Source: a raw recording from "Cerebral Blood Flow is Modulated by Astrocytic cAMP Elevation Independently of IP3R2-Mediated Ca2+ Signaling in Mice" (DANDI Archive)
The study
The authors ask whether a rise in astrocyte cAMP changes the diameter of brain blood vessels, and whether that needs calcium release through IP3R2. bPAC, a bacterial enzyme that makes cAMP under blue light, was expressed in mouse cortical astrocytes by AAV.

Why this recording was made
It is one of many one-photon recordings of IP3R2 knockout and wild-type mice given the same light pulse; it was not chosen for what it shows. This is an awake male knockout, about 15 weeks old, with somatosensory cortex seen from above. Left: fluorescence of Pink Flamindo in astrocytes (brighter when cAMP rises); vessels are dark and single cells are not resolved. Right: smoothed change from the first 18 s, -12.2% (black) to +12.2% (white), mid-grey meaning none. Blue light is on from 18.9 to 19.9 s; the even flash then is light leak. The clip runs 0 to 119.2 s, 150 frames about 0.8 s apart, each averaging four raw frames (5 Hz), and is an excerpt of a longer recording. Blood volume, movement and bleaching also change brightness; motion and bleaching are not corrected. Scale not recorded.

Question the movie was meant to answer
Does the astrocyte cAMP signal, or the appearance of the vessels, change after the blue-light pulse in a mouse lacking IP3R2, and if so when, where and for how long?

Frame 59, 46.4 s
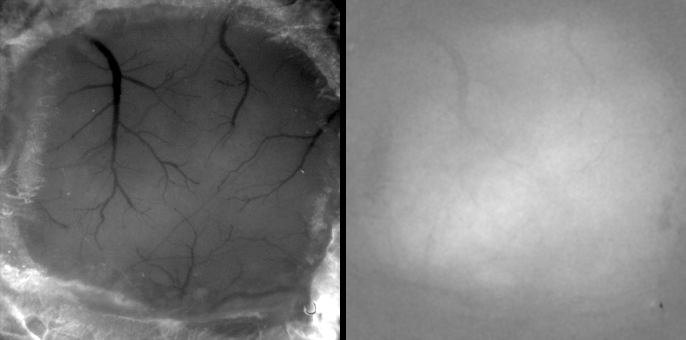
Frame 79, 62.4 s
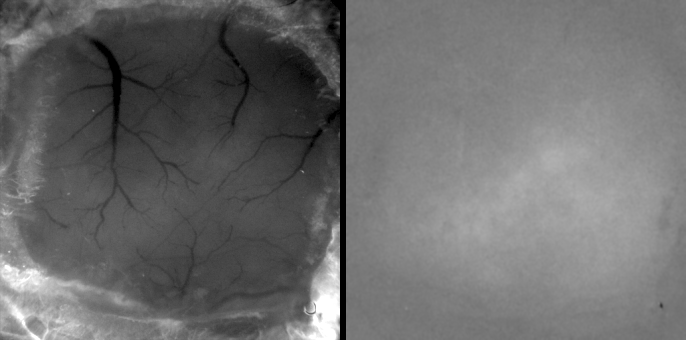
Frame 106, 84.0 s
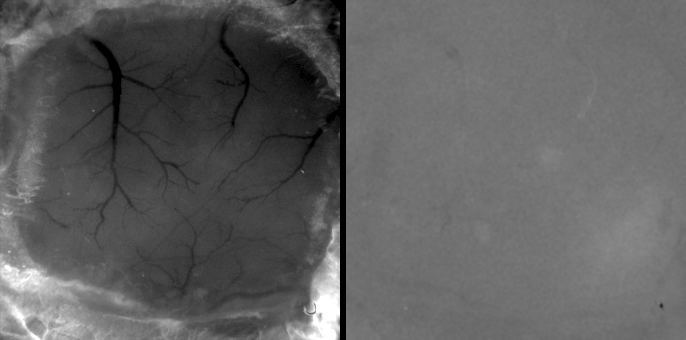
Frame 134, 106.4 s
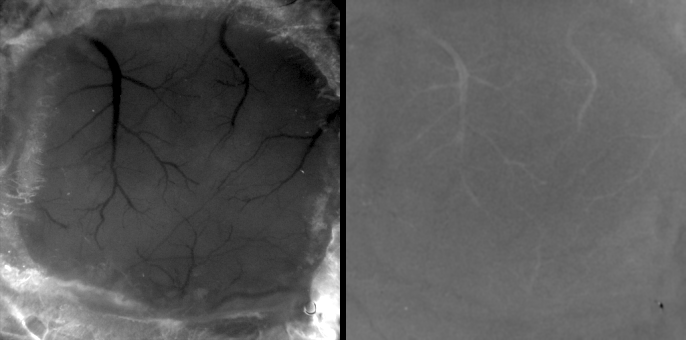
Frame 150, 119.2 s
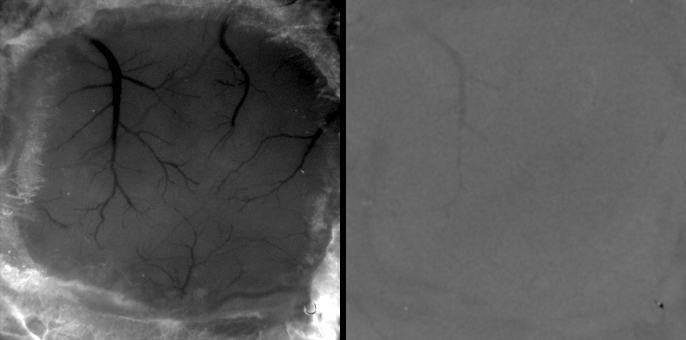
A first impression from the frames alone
Small foci of raised Pink Flamindo outlast the surrounding astrocyte response. Seen: as the broad signal decays, a compact spot emerges at the far end of the band from about 60.8 s. It is clear at 71.2, 77.6 and 84.8 s and still faint at 91.2 to 95.2 s, in a fixed place with soft edges. A smaller lower-central spot does the same. Neither is simply the brightest place at 20 to 30 s; the early core is broad and lower-central, and the longest-lasting spot lies outside it. Inference: local cAMP clearance may be slower, or bPAC/sensor expression higher, for example around AAV injection sites. A compact domain of low phosphodiesterase activity would be more novel. Locally reduced blood volume or uneven bleaching could mimic it.

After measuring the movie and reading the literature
Two fixed cortical spots fade last around them
After one blue flash, two small patches of one mouse's cortex stay slightly brighter than their immediate surroundings for seconds longer, at the same places in both recordings opened from that mouse; why is untested, with uneven expression of the light-driven enzyme the most likely reason.

First, what could not be tested: there was no histology, injection map, unstimulated control, haemoglobin channel, graded light or phosphodiesterase inhibitor. The cause is therefore untested. One test came out partly against my preferred explanation.

What is seen: as the cAMP signal fades after the blue flash, two soft-edged spots remain visible against their surroundings. They rank first and second among compact late peaks in the searched cortex in 2 of 2 recordings of this one mouse, at the same pixels. Late contrast reaches at least the 99.8th percentile of random cortex positions in both. The delay at one-fifth of peak is firm for the upper spot, 7.9 and 3.2 s, and weaker for the lower one, 2.4 and 1.1 s; a tighter ring shrinks both. The spots are not the longest-lasting place: a broad lower-right area is. Nor do they arise at 60.8 s; some contrast is present earlier, under a much larger signal.

Other mice: 2 of 4 show foci, one knockout and one wild-type; 2 of 4 do not. The pattern does not require IP3R2 loss. I claim nothing about how common it is.

Artefact: motion is at most 0.05 pixel and spot and ring nearly meet at the end, against movement or bleaching. Frame averaging, resizing, smoothing and clipping can shape the look and apparent onset, but would not put two foci at the same places twice (inference). Blood volume is unlikely, not excluded.

Cause, inferred: uneven expression remains most likely, about 50%. Fine structure across the field repeats between recordings even without the foci (0.73 late), about 10% more starting cAMP explains most of the misfit, and longer light doses are known to prolong this sensor's response. But a richer enzyme patch should also respond more at onset. The lower spot does; the upper does not reliably (84th percentile in 261), and onset contrast barely predicts delay in this mouse (r 0.16 and 0.13). Resting brightness is hardly raised, and slower clearance fits spot contrast better in 3 of 4 spot-recordings, though the fits are degenerate. Slower local clearance is thus a serious rival, about 30%; a specific low-phosphodiesterase domain is one version.

The nearest paper I opened, PMC5544736, shows dose-dependent amplitude and duration in HeLa cells. What is left as new is the small fixed pattern in cortex. The source paper could not be read, so it may contain it. Modest interest: mainly a caution when averaging decay over the whole field.

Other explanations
Locally slower cAMP clearance, as low phosphodiesterase activity or reactive astrocytes at an injection track (about 30%). For: equal starting dose with 6-9% slower clearance gives lower contrast chi2 in 3 of 4 (main A 111 vs 143; main B 122 vs 135; 261 A 107 vs 124), and lower total chi2 in 4 of 4; A's delay comes without firm extra onset response. Against: it loses on contrast for 261 B (83 vs 78); the fits have degenerate parameters, assumed noise and a fixed linear drift. Untested: inhibitor.
Depth or optical mixing of cells with different kinetics (about 13%). For: one-photon signal is depth-blurred, tails are stretched (1/k 13.9 vs 11.9 s for A). Against: one amplitude factor alone fails in 4 of 4. Untested: two-photon depth imaging.
Local blood volume (about 5%). Against: coupling to global brightness swings is close to the ring's (A 0.979 vs 1.002, B 1.060 vs 1.066 at baseline), and 2 of 2 spots lie off large vessels. B's late coupling differs more (0.991 vs 1.075). Untested: haemoglobin channel.
Bleaching, movement or display (about 2%). Against: spot and ring nearly meet at the end (main A 0.010, B -0.036%), motion at most 0.05 px. B's end value is about 3 standard errors below zero, but opposite in sign to a lingering spot.

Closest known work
Nearest opened: PMC5544736 (passages). Same: Pink Flamindo with bPAC; response amplitude and duration depend on blue-light duration. Differs: HeLa cells, no cortical map. Left as new: small fixed places of delayed decay in cortex, in 2 of 2 recordings of one mouse, cause unknown.
PMC6981284 (opened, passages): cortical astrocytes differ in Pink Flamindo amplitude after noradrenaline; the authors consider uneven viral transfer and argue against it. Amplitude, not decay.
PMC8522238 (opened, passages): longer light pulses give larger and longer cAMP-evoked currents in neurons.
PMC12554215 (opened, passages): DdPAC in cortical astrocytes; no local decay result in passages read.
PMC10487464 (opened, passages): macroscopic imaging in awake mice with astrocyte Gq stimulation; no cAMP decay map in passages read.
PMC7647397 (not opened, abstract opening only): scattering and depth blur in widefield imaging.

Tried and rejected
My first draft said both spots respond more strongly at once. The added random-position test does not support this for A in 261, so it was withdrawn. At 21-26 s neither spot is among the top three DoG peaks in either recording; the arbitrary "core" position has a comparable early excess over its ring (12.58/12.00%), so broad curvature contributes to early contrast.
At 61-68 s in 261, an off-spot peak at (90,121) ties with A (0.42 vs 0.41).
Kinetic fits did not separate more enzyme from slower clearance.
Amplitude-only scaling, motion and bleaching were rejected as sole causes.
view_frames at gain 1.8 saturated early frames; frames 98-120 show both spots.
Processing: the clip averages 4 raw frames, resizes 512 to 340 px, is 8-bit with gamma 0.7, and the right panel is smoothed and clipped in 1.4% of central pixels over frames 27-60. Clipping and the broad signal can make a spot seem to appear late. Smoothing rounds edges. These steps act alike everywhere and would not place the same two late foci in two recordings (inference). The excerpt ends at 119.2 s, so later behaviour and drift are unconstrained.

